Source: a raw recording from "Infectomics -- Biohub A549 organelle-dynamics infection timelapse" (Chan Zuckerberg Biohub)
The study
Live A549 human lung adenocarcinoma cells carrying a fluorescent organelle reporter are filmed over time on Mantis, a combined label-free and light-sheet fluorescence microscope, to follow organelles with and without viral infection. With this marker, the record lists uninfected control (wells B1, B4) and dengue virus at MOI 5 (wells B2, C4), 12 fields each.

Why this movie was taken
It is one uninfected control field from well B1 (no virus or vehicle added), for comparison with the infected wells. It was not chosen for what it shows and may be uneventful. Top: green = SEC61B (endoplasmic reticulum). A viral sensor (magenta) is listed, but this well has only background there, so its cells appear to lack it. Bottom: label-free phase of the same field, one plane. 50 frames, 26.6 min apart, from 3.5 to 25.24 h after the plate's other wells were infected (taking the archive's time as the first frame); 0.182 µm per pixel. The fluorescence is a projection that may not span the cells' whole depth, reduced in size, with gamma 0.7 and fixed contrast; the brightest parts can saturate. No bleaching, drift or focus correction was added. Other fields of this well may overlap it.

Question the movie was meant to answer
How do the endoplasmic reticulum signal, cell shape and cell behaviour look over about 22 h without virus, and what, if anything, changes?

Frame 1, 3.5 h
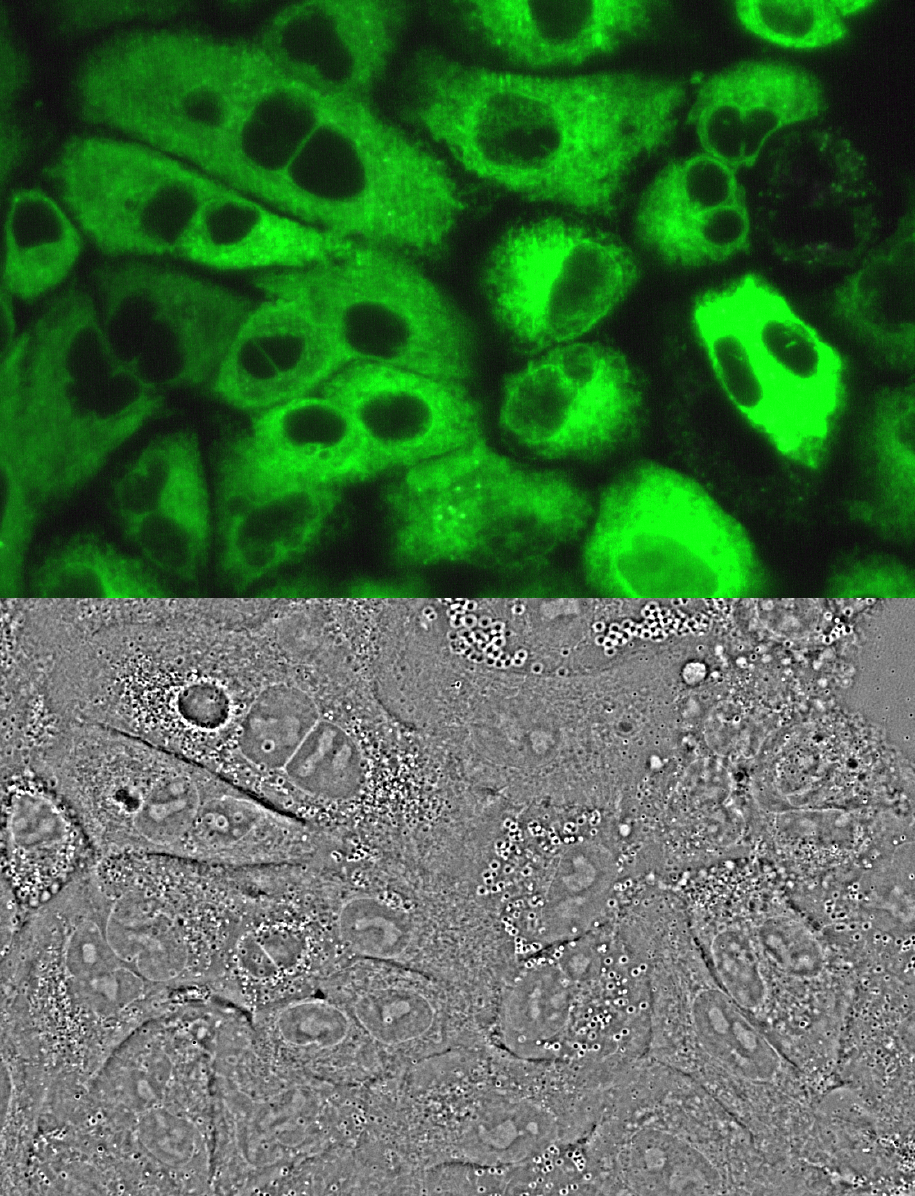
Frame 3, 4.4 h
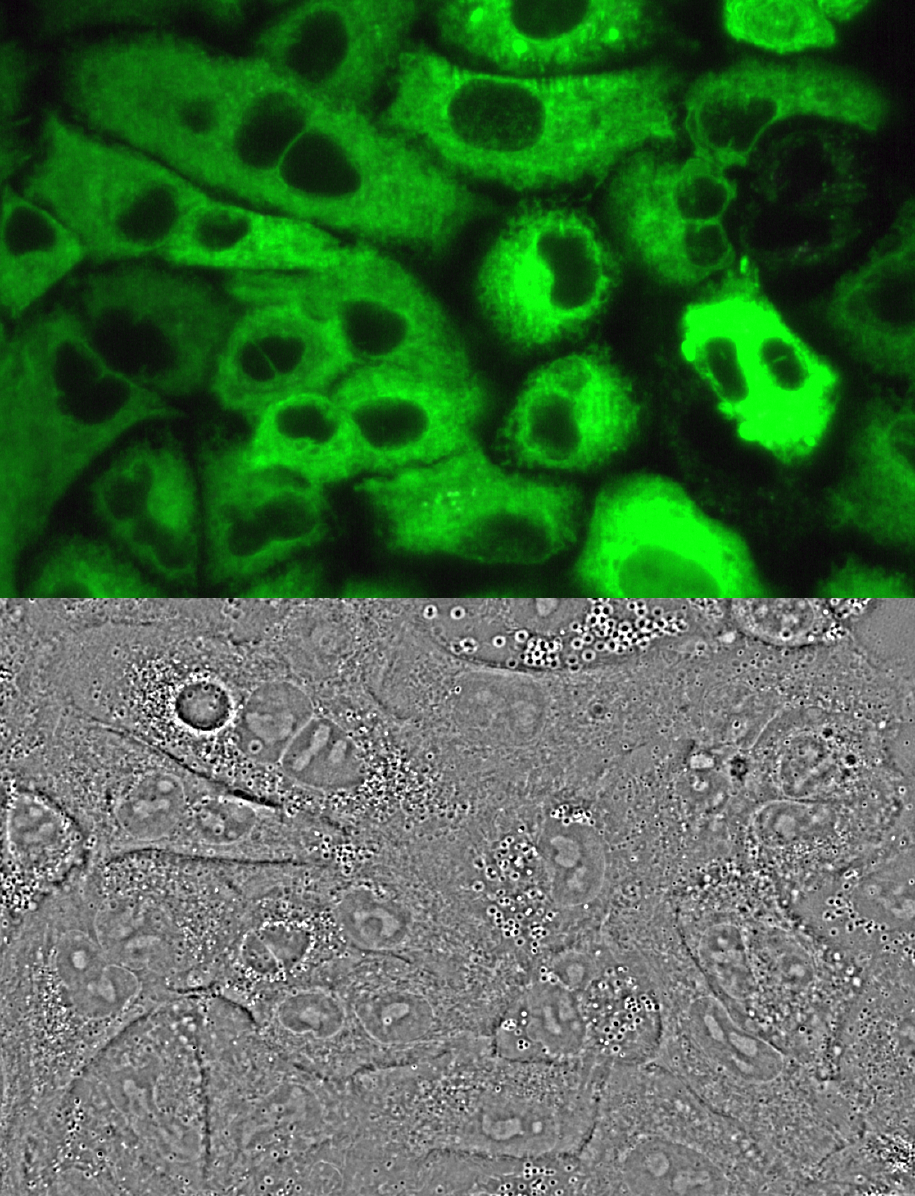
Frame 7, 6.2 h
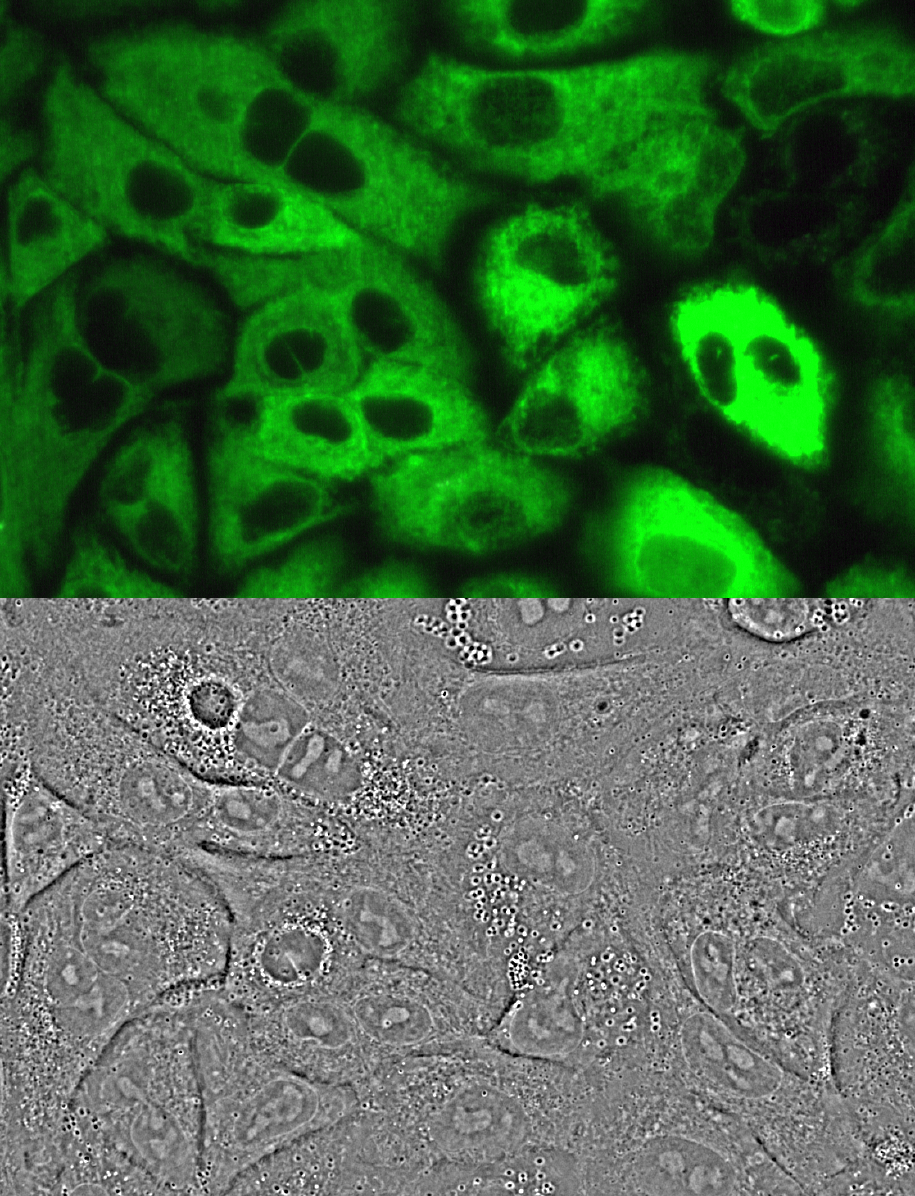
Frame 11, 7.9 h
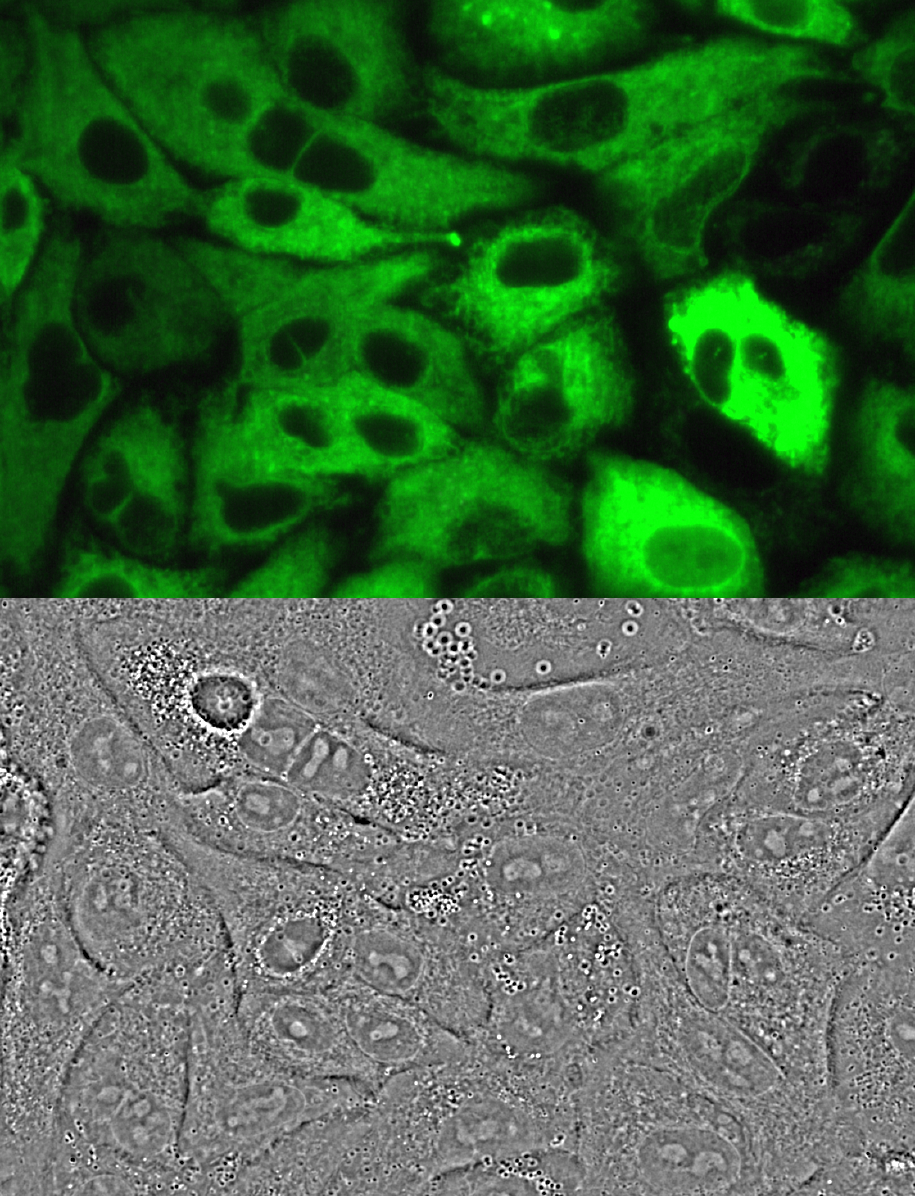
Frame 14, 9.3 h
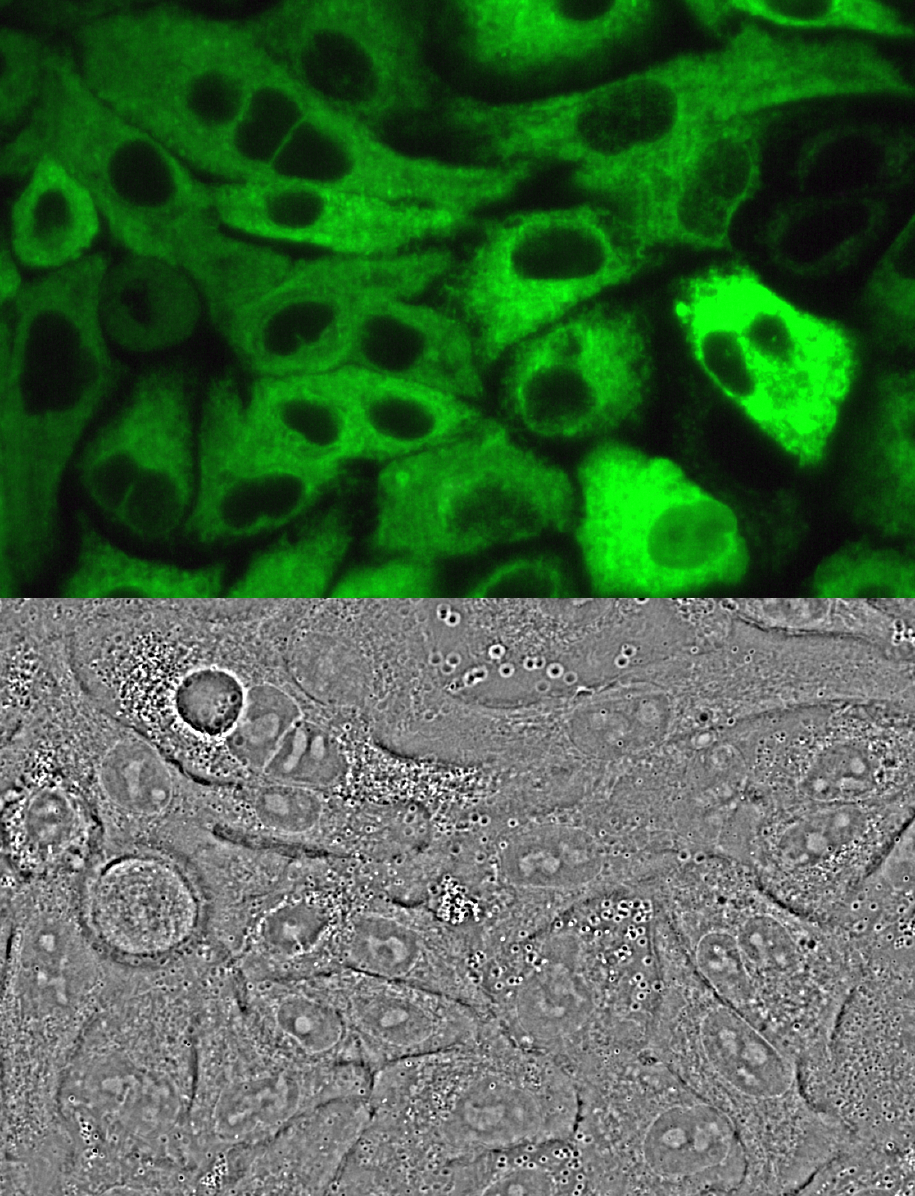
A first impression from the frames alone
Nuclei and dense ER turn slowly as a unit inside three neighbouring cells, all in the same sense. Seen: in the brightest cell the line joining the two nuclei goes from nearly side by side at 3.5 h to steep by about 11.5 h and slightly past vertical by 22 h, a turn of very roughly 80 degrees, while the cell's long axis changes much less. In the upper central cell the dense ER passes from one flank of the nucleus (3.5-4.4 h), round its lower side (about 6-14 h), to the opposite flank (16-20 h), and from about 12 to 18 h the long axis of the nucleus turns with it. In the lower central cell the dense ER and the nuclear lobe also shift by a quarter turn or so. By eye all three turn counterclockwise as displayed. The notes read these as separate episodes of polarising and relaxing. A slow rotation of a coupled nucleus-centrosome-ER unit would explain both the travelling dense ER and why the flattened nuclear side keeps following it. Known: nuclei rotate in many cultured cells through dynein and microtubules, and some cells show a handed actin swirl. Inference: the shared direction could be handedness, shear from neighbours, or chance in three cells. The nucleus of the bright lower cell also turns, but I could not read its direction.

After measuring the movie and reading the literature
Nuclei turn, but not all one way
In the uninfected lung cancer cells measured, many nuclei slowly turned by tens of degrees, and in one of three closely examined cells the dense membrane network beside the nucleus turned and reversed with it, but clockwise and counterclockwise turns were about equally common.

Two things asked of this finding could not be met. Nothing is inhibited and no cytoskeleton is labelled, so the cause of turning is untested; and the idea of a single rigid unit turning in all three cells came out against the data.

What is seen is that nuclei turn. I matched the nucleolar pattern of each nucleus in the label-free image from frame to frame; artificial turns came back within 3 degrees in 38 of 39 tests.

In 1 of the 3 named cells, the upper one, nucleus and ER clearly go together. The nucleus turned 188 degrees counterclockwise as displayed and the ER-dense side 183 degrees, correlation 0.91. The first reader missed that both turn back partway, the nucleus by about 67 degrees, before going on. The ER was ahead of or behind the nucleus by tens of degrees at times, so even here coupling is not stiff.

The other two fit less well. In the bright binucleate cell the line between nuclei first swings clockwise, then counterclockwise, net 72 degrees, with little change in cell axis. One nucleus turns with it, the other turns back and later catches up in part, and the ER asymmetry measured there goes the opposite way. In the lower cell nucleus and ER advance together, then the nucleus swings back 78 degrees without the ER.

The shared direction fails. Of 115 tracks in six movies, 56 turned counterclockwise and 59 clockwise; larger turns split 22 to 30, and 8 to 7 in this movie. Close neighbours do not agree in sign; a slight excess at one middle distance, 46 of 74 pairs, is unadjusted. All five other movies show turning, including one dengue field.

Across nuclei the ER follows only modestly: correlation 0.32, or 0.23 without the upper cell, and 0.31 with a ring that ignores nuclear shape. These windows reuse nuclei, so significance is overstated. Of 28 large rotators, 11 have ER curves that run against the nucleus.

A single phase plane and a partial-depth projection could hide or mimic turns by tilt, but would hardly give the same reversal in both channels of the upper cell.

The record has no paper. The nearest work opened shows isolated Caco-2 nuclei and cytoplasm rotating together, never counterclockwise, through actomyosin. What remains new is a small case: co-turning that reverses in a crowded A549 layer without handedness.

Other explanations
1. Intrinsic handedness. Test: sign counts in 115 tracks, 56/59, Wilcoxon p=0.44; controls 47/49. An unknown mirror flip common to all movies cannot hide a shared sign. About 3% for a strong bias; a weak one is not excluded, nor one confined to isolated round cells.
2. Shear or gear coupling by neighbours. Test: sign sharing 3/9 under 90 px, 7/22 at 90-140 px; step correlation 0.133 and 0.002. Against my reading: 46/74 share sign at 140-250 px, slightly above half (115/210 beyond), unadjusted and with pairs reusing nuclei; the 0.133 bin includes nuclei of one cell. About 7%.
3. Separate polarising and relaxing of ER, with nuclei deforming or tilting. Not the account for the upper cell, where nucleoli turn with axis and ER. It may be right for the lower cell after f39 and for the bright cell, and for the 11 of 28 large rotators with opposed ER curves. About 15% as the main account.
4. Drift, focus, bleaching or matching noise. Brightness falls and saturation drops from 3% to 0, but phase texture is independent of it. Summed steps accumulate noise, so small net turns are uncertain; large turns in the upper cell are confirmed by eye and by axis. About 3% for the large turns.

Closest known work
Nearest opened: PMC12387757 (eLife 2025; passages read). Same: carcinoma epithelial nuclei rotate, tracked by nuclear texture, and surrounding cytoplasm circulates in the same direction, about 50 deg/h (fastest episodes here about 38-39 deg/h). It reports dependence on actomyosin. Differs: singly isolated Caco-2, none counterclockwise, persistent over 8 h, no ER angle in the passages read; here crowded A549, both directions, episodic, reversing. It also cites counterclockwise nuclear rotation in human fibroblasts (Tee et al.; not opened).
PMC6237597 (passages read): nuclear rotation in Caco-2 forming a confluent epithelium, so crowding is not new either.
PMC9120458 (abstract only): ER remodelling affects nuclear position, not rotation.
PMC10942803 (abstract only): organelle asymmetry reflects myoblast chirality.
Left as new: one A549 cell with an ER angle and nucleolar angle followed together through a reversal. Classic dynein and actomyosin rotation papers are recalled, not opened; my searches did not return them.

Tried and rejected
Common handedness (sign test, Wilcoxon, per-movie counts): none. Neighbour coordination: not supported, apart from an unadjusted 46/74 at 140-250 px. Rigid pair turning: rejected. Persistence: step autocorrelation 0.14 at lag 1, 0.06 at lag 3, near 0 after. ER-ring geometry: coupling survives a circular ring.
Could projection or excerpting make it? Phase is one plane, so tilt or focus change can mimic or hide a turn, and the ER projection may omit depth and shift the apparent ER side; gamma was undone before ER angles, but saturation cannot be, which blunts the bright cell. A shared reversal in phase texture and ER is hard to get from either alone. Frames are 26.6 min apart and steps over 50 deg were discarded, so fast turns would be missed. The three cells were selected by eye.
Other limits: hand-placed centres in the lower cell's early frames; only nuclei that segment as dark holes; one dengue field, so no infection comparison; one guessed PMC id opened an unrelated item.

